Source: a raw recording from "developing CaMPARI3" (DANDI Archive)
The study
CaMPARI is a fluorescent calcium sensor that violet light converts permanently from green to red while calcium is high; its fluorescence also dims reversibly when it binds calcium. To develop CaMPARI3, CaMPARI1 and candidate variants were expressed in mice with viral vectors and compared by two-photon imaging of the living visual cortex.

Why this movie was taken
It is one of many recordings made to compare variants. Mouse phpV10-4 (P60) expresses CaMPARI1 variant 10 after retro-orbital injection of a PHP.N-capsid virus. It was recorded during visual stimulation (type and timing not stored), 80 µm deep by the recording's name, at 950 nm. Left: fluorescence, darker when calcium rises. Right: same area, fall below each pixel's 85th percentile in this clip, in noise units (black 1, white 19), so dimming looks white. Clip 0 to 59.6 s, 150 frames 0.4 s apart, each averaging 12 raw frames; smoothed in time (0.40 s) and space, more on the right. It is a 172x172 px crop of a 512x512 field, enlarged 2-fold, chosen using the authors' traces, so not a random sample. Scale not recorded. Motion and bleaching are uncorrected; they, noise mottle, stray light or vessel shadows can also show on the right.

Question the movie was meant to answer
Does the sensor's fluorescence change in living cortex during the recording, and if so where, when and for how long?

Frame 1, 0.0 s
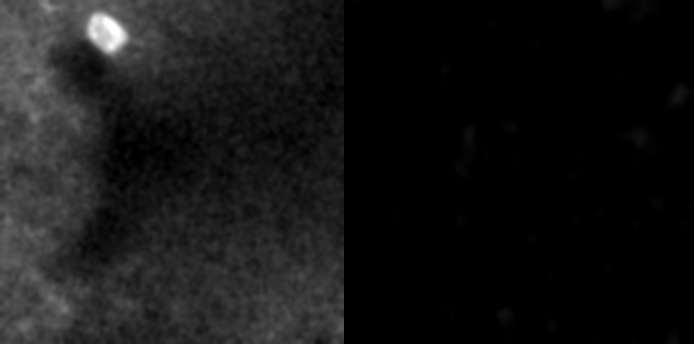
The tissue is superficial visual cortex in a living mouse, where neurons carry a CaMPARI1 variant delivered through the blood by a PHP.N virus. When a neuron fires, calcium enters through voltage-gated channels, and synaptic input can raise it locally in dendrites; pumps and exchangers then clear it. Calcium-bound calmodulin in the sensor dims the green fluorophore reversibly, so activity should appear as darkening that recovers. Violet light would be needed for permanent conversion to red, and none is mentioned for this recording. The experiment asks whether visual stimulation produces such dimming.

One compact, strongly expressing cell body dominates the field, probably a neuron, with a slightly darker interior that may be its nucleus. The fainter, grainy signal beside it is probably neuropil, the mesh of dendrites and axons. The dark, curved region next to this cell and neuropil is probably a surface vessel or its shadow, since blood lacks sensor and absorbs light.

At this moment the soma and neuropil are near their bright reference level, with only faint, scattered dimming on the map. This fits low resting calcium, although unbleached sensor would also look bright at the start, and one frame cannot establish a baseline.

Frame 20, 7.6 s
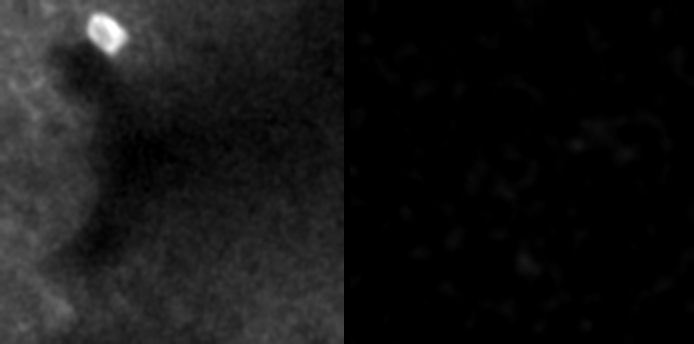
The strongly expressing neuron shows no clear calcium response over these first 7.6 seconds. Its soma stays bright, with almost nothing over it on the map, so sensor in the cell body probably remains mostly calcium-free. From about 6 s, though, the cell loses roughly 3% of its fluorescence and has not regained it by 7.6 s. This does not prove the neuron is silent: one or a few spikes could admit too little calcium, cleared too quickly, to stand out.

That small loss is shared. The neuropil and even the dark, vessel-like region lose about 2% at the same moment, and weak dimming flecks return thinly across the field with no outline of a cell or dendrite. A common cause such as bleaching, a slight change in the light or a small tissue shift explains this better than synaptic calcium entry.

The soma's bright rim and greyer centre persist, supporting a nucleus with less sensor; CaMPARI is generally kept out of the nucleus by an export signal. The dark, curved region also persists, as expected for a vessel or its shadow.

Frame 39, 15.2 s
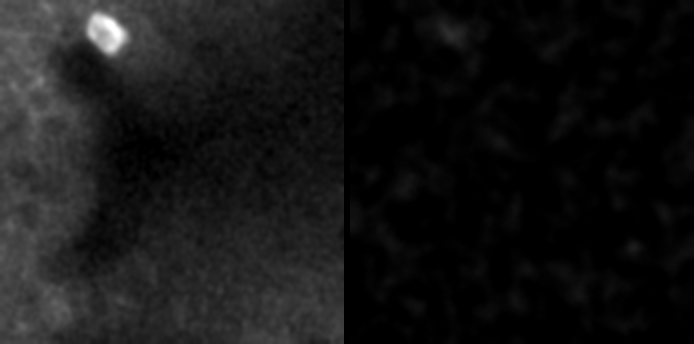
The bright neuron gives its first weak but sustained candidate calcium response. After several seconds near the reference level, its soma begins to dim at about 12.0 s, deepens steadily to about 7% below that level by 14.4-14.8 s, and has barely recovered by 15.2 s. This could be a modest run of spikes that admits calcium through voltage-gated channels and keeps some sensor bound and quenched.

The change is small, and the map shows it best on one side of the soma, but nearly all of the cell body dims, rim and centre alike, while its outline keeps its place and sharpness. That favours quenching over movement of a bright edge. The surrounding tissue loses only about 1% over the same seconds, so a loss of light or bleaching accounts for only part of it. A slow onset at this size still leaves some doubt, and recovery has not been seen.

By 15.2 s, faint dimming also spreads across the field, including the dark area, with no cellular outline. A small overall drop in signal explains this better than coordinated synaptic calcium entry.

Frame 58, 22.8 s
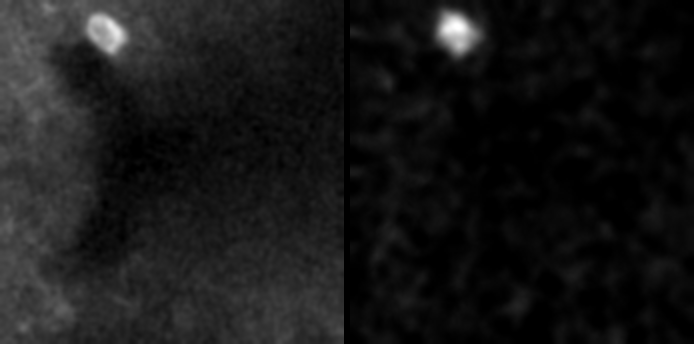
The strongly expressing neuron now gives its first large calcium response. Weak dimming lingers in its soma through 15-17 s and has eased only partly by 19 s, to about 4% below the early level. The soma then dims again from about 19.6 s, faster after 21 s, and by 22.8 s it has lost about a quarter of its fluorescence, with no recovery yet. The dimming fills the cell body's outline, and its bright rim turns visibly greyer. A build-up over about three seconds suggests repeated spiking, with calcium entering faster than pumps and exchangers remove it, so more sensor is bound and quenched. Slow sensor binding could also stretch the rise.

The surrounding tissue and the dark region also lose about 1-2%, far too little for bleaching or a general loss of light to explain the soma. The neuropil texture softens somewhat by 22.8 s, so a slight focal shift remains possible, although the soma keeps its outline. Recovery in place would strengthen the calcium reading. Without the stimulus timing, this rise cannot be called visually evoked.

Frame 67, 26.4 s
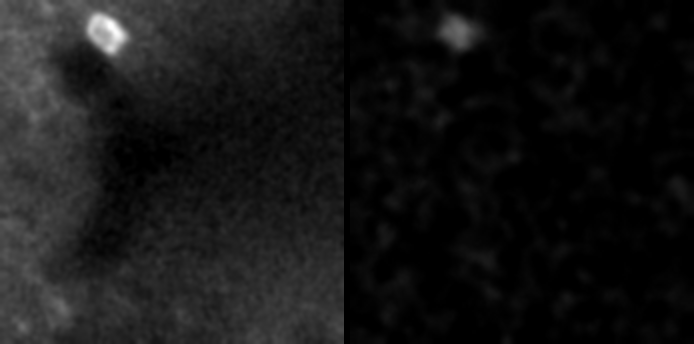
The neuron's calcium response peaks and then reverses by more than half. Dimming strengthens to a maximum at about 23.2-24.0 s, when the soma is about 27% below its quiet level, then falls steadily through 25.6 s. By 26.4 s a moderate patch, about 12% dimming, remains over the soma, and its rim is brighter again. Calcium entry has probably slowed or stopped, so pumps and exchangers are lowering calcium and the sensor is releasing it and regaining fluorescence. The fall takes more than two seconds, which may reflect slow unbinding from the sensor as well as clearance, or a few continuing spikes; CaMPARI1 is known for slow calcium unbinding [PMC6202339].

This recovery in place, with the cell's outline unchanged and its edges nearly as sharp, supports reversible calcium quenching and rules out bleaching or permanent conversion as the main cause. A transient focal shift is less likely, though not excluded. A faint extension at one edge of the soma around 24.0-24.8 s might be a proximal dendrite, but is too weak to be sure.

The neuropil dips by about 2% near the peak and partly recovers. The dark, vessel-like region dips by a similar fraction, so light, focus or out-of-focus signal explains this at least as well as a network response.

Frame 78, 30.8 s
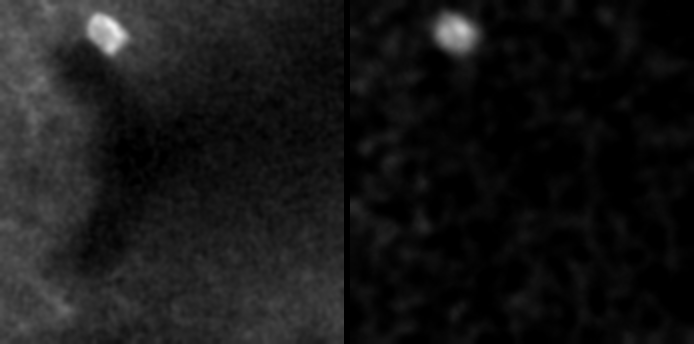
The neuron enters a second calcium rise before fully recovering from the first. Residual dimming holds roughly steady over the soma until about 27.2 s, then strengthens slowly from 28.0 s, and by 30.8 s it fills the cell body's outline. The likeliest cause is renewed spiking that admits calcium faster than pumps and exchangers remove it, adding to sensor still bound from the first response. The climb is gentler than the first, about three seconds and still rising, which suggests sparse or gradually quickening firing, although slow sensor kinetics would also smooth it.

The soma's rim and centre are both greyer by 30.8 s, but the cell holds its position and its edges stay as sharp as before, which gives little support to a focal shift. The incomplete recovery could include some bleaching, but bleaching alone would not explain this rebound in dimming after a partial recovery.

The neuropil shows only brief flecks, including a faint arc at 28.0 s that does not persist, so clear activity remains confined to this neuron.

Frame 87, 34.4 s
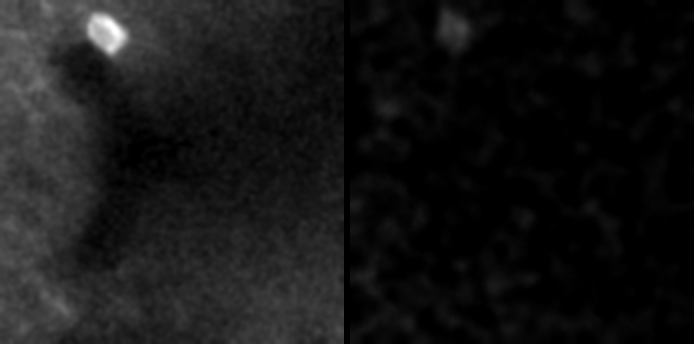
The neuron's second calcium response peaks and then subsides. Dimming over the soma is strongest around 31.2 s, is still high at 32.0 s, then falls through 33.2 s to a weak remnant at 34.4 s, as the soma's rim brightens and its contrast with the centre returns. Spiking has probably slowed or stopped, letting pumps and exchangers lower calcium and the sensor unbind. Recovery again takes about three seconds, so clearance, sensor unbinding or a few late spikes may set the pace.

A second rise and recovery in the same cell strengthens the case for reversible quenching over bleaching. The remnant is narrower than the earlier patch, however, which could reflect uneven recovery or a slight shift of the cell.

In the neuropil across the dark region, a faint patch recurs in about the same area from 32.8 to 34.4 s. Local dendritic or axonal calcium is possible, but its changing shape and near-noise strength make small tissue movement or noise at least as likely.

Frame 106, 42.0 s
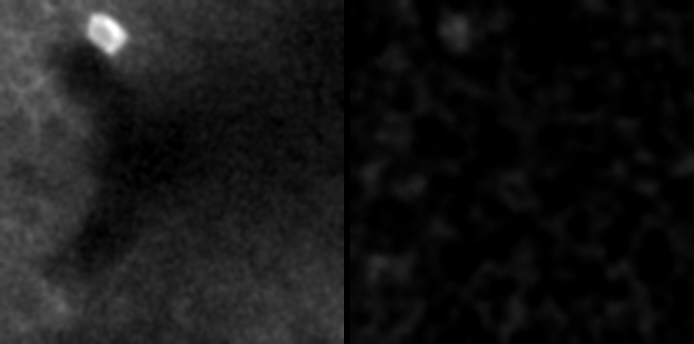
The neuron produces a third calcium response and again largely recovers. Dimming over the soma strengthens by 35.6 s, is strong from 36.8 to 38.4 s, then falls through 39.6 and 40.8 s to a weak remnant at 42.0 s, when the bright rim is sharp again. Renewed spiking has probably loaded the cell with calcium, followed by clearance and sensor unbinding over three to four seconds.

The three large rises begin near 19, 27 and 35 s, about 8 seconds apart. The weaker dimming that set in near 12 s falls on the same schedule, so it now looks like a real, smaller response. Such regularity could reflect a repeating visual stimulus, but rhythmic spontaneous firing remains possible without stimulus times. Slow tissue movement is less likely, because the cell's outline stays put through each dip.

The neuropil stays near noise. Its faint patch sits elsewhere at 35.6 and 38.4 s than at 34.4 s, and is not evident at 36.8 s, which weakens the case for local dendritic or axonal calcium.

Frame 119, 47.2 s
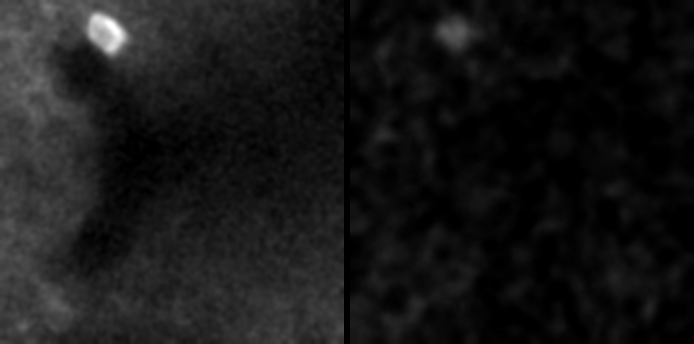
The neuron fires up a fourth calcium response, on the schedule set by the earlier ones. Dimming over the soma is faint at 42.8 s, returns weakly at 43.6 s, builds through 44.8 s to a maximum around 45.6-46.4 s, and is already falling at 47.2 s. Repeated spiking has probably raised calcium for about three seconds, and clearance with sensor unbinding is now starting to win.

At 42.8 s the cell regains about the level it had just before the first large response, so most of the dimming since then was reversible. It still sits about 5% below its level early in the clip, and the surrounding tissue has declined by a few per cent too, so slow bleaching or another shared loss probably contributes a little. Onsets near 12, 19, 27, 35 and 43 s strengthen the case for a repeating drive, most simply the visual stimulus.

The dimming patch bulges slightly at one edge of the soma near its maximum, possibly a proximal dendrite or small cell movement. The surrounding tissue dips by about 1% only after the soma has begun to recover, so a general dimming did not drive the somatic response, and no clear neuropil response accompanies it.

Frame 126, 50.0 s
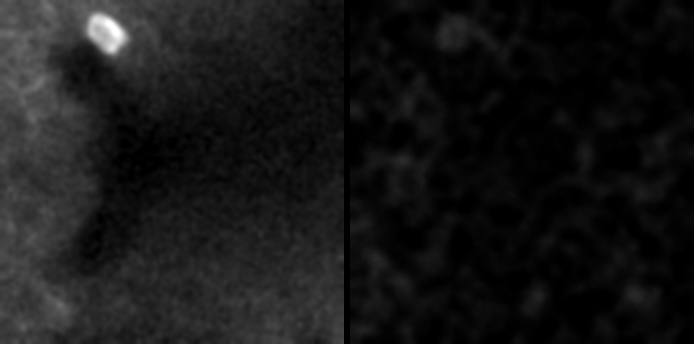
The neuron's fourth calcium response winds down, but a weak remnant stays. Dimming over the soma falls from 47.2 to 48.8 s, then levels off at a faint, rounded patch from 49.2 to 50.0 s, while the cell's rim is bright and well defined. Most of the calcium load has probably been cleared and most sensor has unbound. The plateau could be residual calcium, slow sensor unbinding, a little bleaching, or the first spikes of a next response, which the earlier spacing would put near 50-51 s; no new rise is visible yet.

At 50.0 s a faint streak leads away from the soma, possibly a dendrite, but it is near noise. Fine neuropil texture also looks crisper then, so a slight focal change could contribute and slow tissue movement remains a rival explanation.

In the neuropil across the dark region, a weak patch lasts from 48.8 to 49.6 s and then fades, too faint to call synaptic or dendritic calcium.

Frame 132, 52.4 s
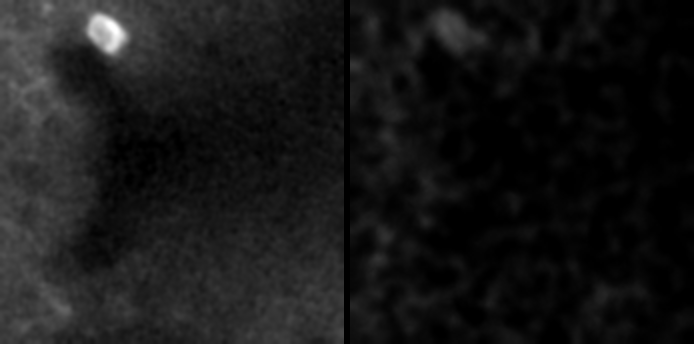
The neuron probably begins a fifth calcium response, after clearing more of the load left by the fourth. The faint patch over its soma shrinks to a small, off-centre remnant by 51.2 s, then dimming spreads back across the cell body from about 51.6-52.0 s and is stronger by 52.4 s. New spikes have probably started to admit calcium faster than it is removed. The response is still weak, and the soma's rim remains bright. Its onset comes roughly 8-9 s after the fourth, a little late but compatible with a repeating drive.

The neuropil across the dark region also dims faintly and more widely at 52.0-52.4 s. Shared synaptic input could do this, but the patches are near noise, and a slight tissue shift could affect both neuropil and soma, especially as the soma's patch again bulges at one edge. The possible dendritic streak from 50.0 s fades by 50.8 s, so it gains no support.

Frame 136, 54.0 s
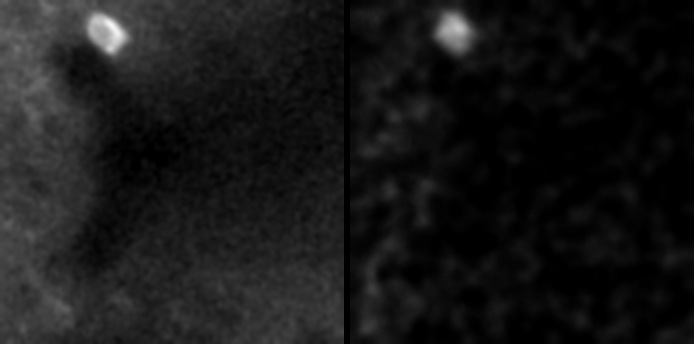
The neuron's fifth calcium response is now clear and still growing. Dimming over the soma changes little from 52.4 to 52.8 s, then strengthens steadily through 53.2 and 53.6 s and fills the cell body's outline by 54.0 s, while its rim turns greyer. The slow start and steeper climb would fit a few early spikes followed by faster firing, with calcium entering faster than pumps and exchangers remove it, although slow sensor binding could also delay the visible rise.

The bulge at the soma's edge fades as the somatic dimming grows. A proximal dendrite sharing the calcium load would more likely dim along with the soma, so slight cell movement or noise now explains the bulge better.

The neuropil's slight overall dimming holds nearly level from 52.4 to 54.0 s while the soma's deepens, and its individual patches shift, which weakens the suggestion of shared synaptic input without excluding it. Its texture softens slightly by 54.0 s, as at the first peak, so a recurring focal shift may still contribute.

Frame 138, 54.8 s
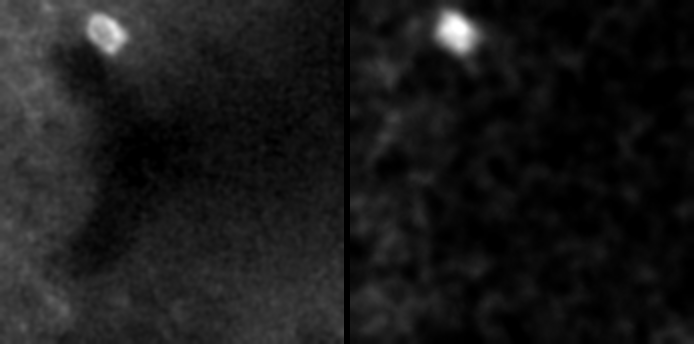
The neuron's fifth calcium response keeps growing fast, with no sign yet of a peak. Dimming over its soma deepens at each step from 54.0 to 54.8 s and reaches the top of the map's scale in a small central part of the cell body, while the rim turns visibly greyer. Spiking is probably continuing, with calcium still entering faster than pumps and exchangers remove it, so more sensor is bound and quenched. Sensor binding that lags the calcium could carry the rise on briefly after firing slows.

The rim and darker centre stay distinct as the cell dims, which favours quenching over the focal shift suggested at 54.0 s, though slight movement is not excluded. A faint streak leaves one corner of the soma at 54.8 s, possibly a proximal dendrite, but it is near noise and seen only once.

The neuropil across the dark region now dims weakly but broadly as the soma does, by about 1% over this step, with an oblique row of spots within it. Shared synaptic input is possible, but the dark, vessel-like region dims by almost as much, so a common change in light or focus is at least as likely.

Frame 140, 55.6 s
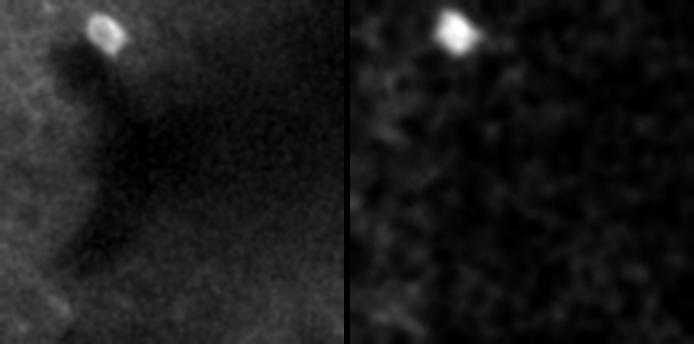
The neuron's fifth calcium response reaches its maximum. Dimming peaks at about 55.2 s, when the soma is about 26% below its quiet level, as deep as in the first large response, and has scarcely changed by 55.6 s. Calcium entry has probably come into balance with removal by pumps and exchangers, or the slow sensor is holding the signal up after firing has eased.

The dimming involves the whole cell body, rim and centre alike, and the cell's outline stays put, so quenching explains it better than a tissue or focal shift, even though the patch bulges slightly at a different edge. The possible dendritic streak weakens by 55.2 s and is gone by 55.6 s although the soma stays dimmed, which argues against a dendrite sharing the calcium load.

The neuropil is also at its dimmest of the clip so far, about 2% below its level before this response. The dark, vessel-like region has dipped by a similar fraction, so this broad change cannot be assigned to synaptic or dendritic calcium. The oblique row of spots does not persist, and other faint patches replace it.

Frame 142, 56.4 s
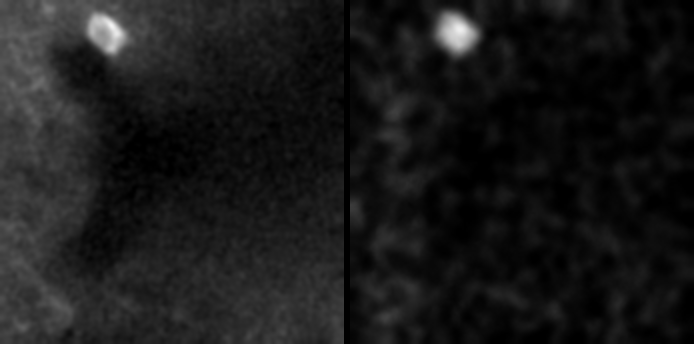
The neuron's fifth calcium response has passed its maximum and recovery begins. Dimming over the soma eases slightly by 56.0 s and more clearly by 56.4 s, while the cell's rim brightens and separates again from its greyer centre. Spiking has probably slowed, so pumps and exchangers now remove calcium faster than it enters and the sensor starts to unbind. Much of the dimming remains, as expected early in a recovery that took about three seconds after earlier responses.

The dimming falls across the whole cell body, which fits a shared drop in somatic calcium. The pointed bulge at its edge softens as the rim sharpens, however, so a small focal or tissue shift may still contribute.

In the neuropil across the dark region, a weak pair of patches stays in roughly the same area through 56.4 s, even as the soma recovers. Local dendritic or axonal calcium is possible, but the patches change shape and stay near noise, so slight movement explains them at least as well.

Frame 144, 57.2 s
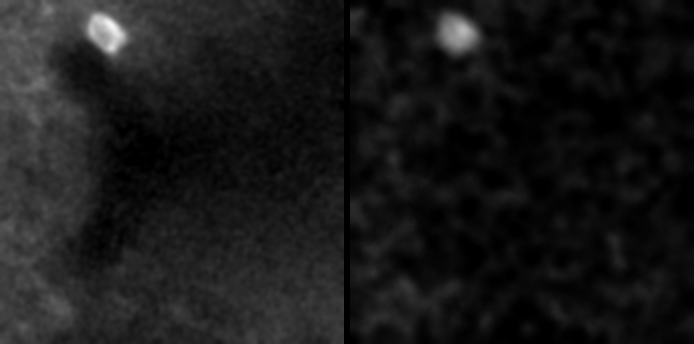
The neuron continues to recover from its fifth calcium response. Dimming over the soma lessens at 56.8 s and again by 57.2 s, when it is clearly below its maximum but still well above the surrounding noise, and the cell's rim is brighter. Firing has probably slowed or stopped, leaving pumps and exchangers to lower calcium while the sensor unbinds and regains fluorescence. The decline is gradual, as in earlier recoveries, so slow unbinding or a few late spikes may still stretch it.

The remaining dimming is slightly stronger toward one side of the soma. Uneven sensor around the nucleus could cause this, but so could a small cell shift, and the off-centre remnant after the fourth response leaves both open.

In the neuropil across the dark region, the weak pair of patches turns into a faint arc at 56.8 s and has mostly faded by 57.2 s. That favours noise or slight movement over sustained dendritic or axonal calcium.

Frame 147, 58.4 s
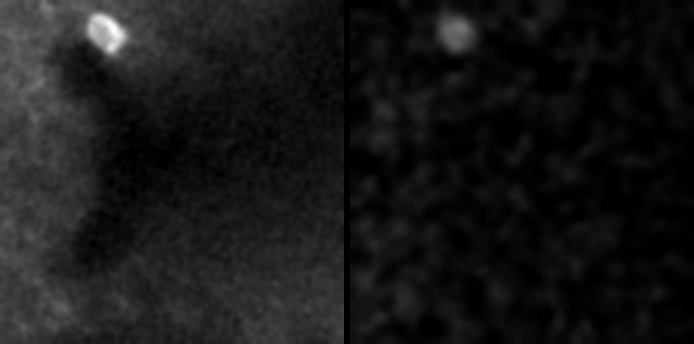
The neuron keeps recovering from its fifth calcium response, but has not yet returned to rest. Dimming over the soma falls at 57.6 s and again by 58.0 s, then changes little to 58.4 s, while the cell's rim is bright and stands out sharply from its greyer centre. Pumps and exchangers have probably removed much of the calcium load, letting sensor unbind and regain fluorescence. About three seconds after the peak, a moderate remnant of about 12% persists, much as it did three seconds after the equally deep first response. Slow unbinding after a large load or a few late spikes could explain this, and some bleaching may add to it.

The remaining dimming is more even across the soma than at 57.2 s, so the earlier one-sided excess was probably transient, from slight movement or noise, rather than a fixed difference in sensor around the nucleus.

The neuropil brightens slightly as its broad, weak dimming of the last few seconds eases, with only faint flecks left. That small recovery resembles the soma's in timing but extends over the whole field, so strong recovery is detectable only in this cell.

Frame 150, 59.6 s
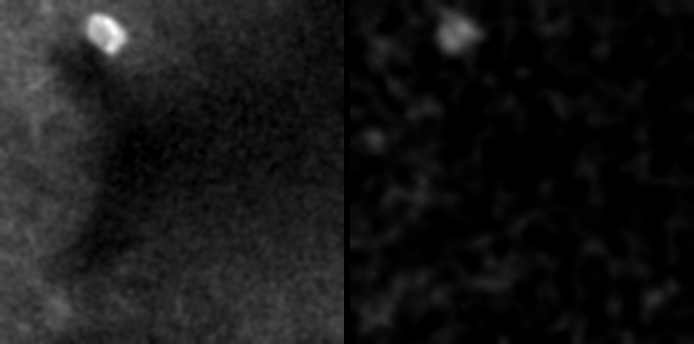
The neuron's recovery stalls, and the clip ends before it returns to rest. Moderate dimming stays over its soma from about 58.0 to 59.6 s, deepening slightly near 58.8 s. Residual calcium, slow unbinding, late spikes or some bleaching could hold it there. The eight-second spacing would put a sixth large response near 59 s, so its first spikes may be offsetting the recovery, much as the second response began before the first had cleared; no clear rise is visible.

The patch looks pointed and split into two lobes at 59.6 s, and streaks and flecks sharpen in the neuropil. The last frame is noisier than those before it, and neither the cell nor the tissue has moved measurably, so these shapes say little about movement or dendrites. A small neuropil spot strengthens from 58.8 to 59.6 s; it has no dendritic outline and cannot be read as local calcium entry.

Overall, one neuron dimmed weakly from about 12 s and then strongly five times between about 19 s and the end, partly or largely recovering each time. This supports reversible calcium quenching on a regular cycle, although missing stimulus times leave a visual cause unproven.

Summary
In this superficial visual cortex, the CaMPARI1 variant reports firing as reversible dimming. Spikes admit calcium through voltage-gated channels, calcium-bound sensor is quenched, and fluorescence returns as pumps and exchangers clear calcium and the sensor unbinds.

One strongly expressing cell, probably a neuron, accounts for nearly all the clear change. Its soma stayed bright at first, dimmed weakly (about 7%) from about 12 s, then strongly five times, with onsets near 19, 27, 35, 43 and 51 s and maxima at about 23.6, 31.2, 38, 46 and 55.2 s. Peak dimming was roughly 27, 20, 19, 16 and 26% after allowing for the surroundings. Each rise took about three to four seconds and each recovery about three to four, probably reflecting bursts of spikes smoothed by clearance and sensor kinetics. Recovery was often partial: about 12% dimming remained at 26.4 s and 59.6 s, and about 5-6% at 42.8 and 51.2 s, part of it probably slow loss shared with the tissue. The whole field, including the dark vessel-like region, dipped by only 1-2%.

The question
Answered for one cell. Fluorescence falls convincingly and reversibly in one soma around 23-24, 31, 37-38, 46 and 55 s, for about seven to eight seconds from onset to the next turning point, after a weaker dip at 12-18 s. Repeated recovery argues against bleaching or permanent conversion as the main cause. Movement is unlikely to be the main cause: the outline shifts by under 2% of the cell's width, its edges stay nearly as sharp, and rim and centre dim together.

The weak field-wide dips cannot be assigned to neuropil calcium, because the vessel-like region shares them. Without stimulus times a visual cause is not shown, and one selected cell cannot rank this variant.

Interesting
1. The soma's dips recur about every 8.0 seconds, and each rise lasts about four. In a second recording from this mouse, the whole field also cycles every 8.0 s, lower for about four seconds and higher for about four. A published CaMPARI1 study in mouse visual cortex used gratings of eight directions for 4 s, each followed by 4 or 8 s of grey, repeated five times [PMC9871923]; 40 such 8-second trials would nearly fill this recording's 321 s. The neuron is therefore probably visually driven. I am confident of the period and moderately confident of the cause; stray stimulus light could produce the field-wide cycle. Stimulus timestamps and a no-stimulus recording would decide.

2. The two deepest responses, the first and the fifth large ones, are equal in size and about 32 s, or four cycles, apart. If eight directions were shown in order, these would be opposite directions of one orientation, so the cell may prefer that orientation. This is a guess from one pair; averaging all five repeats in the full recording would test it.

3. The soma responds strongly without a separable neuropil response, while this cell is far brighter than its surroundings. Activity may be sparse, or weak neuropil signal may hide it. High sensor load could also buffer calcium and slow recovery. All this is tentative; comparing cells across expression levels, with a second calcium indicator in the neuropil, would test it.

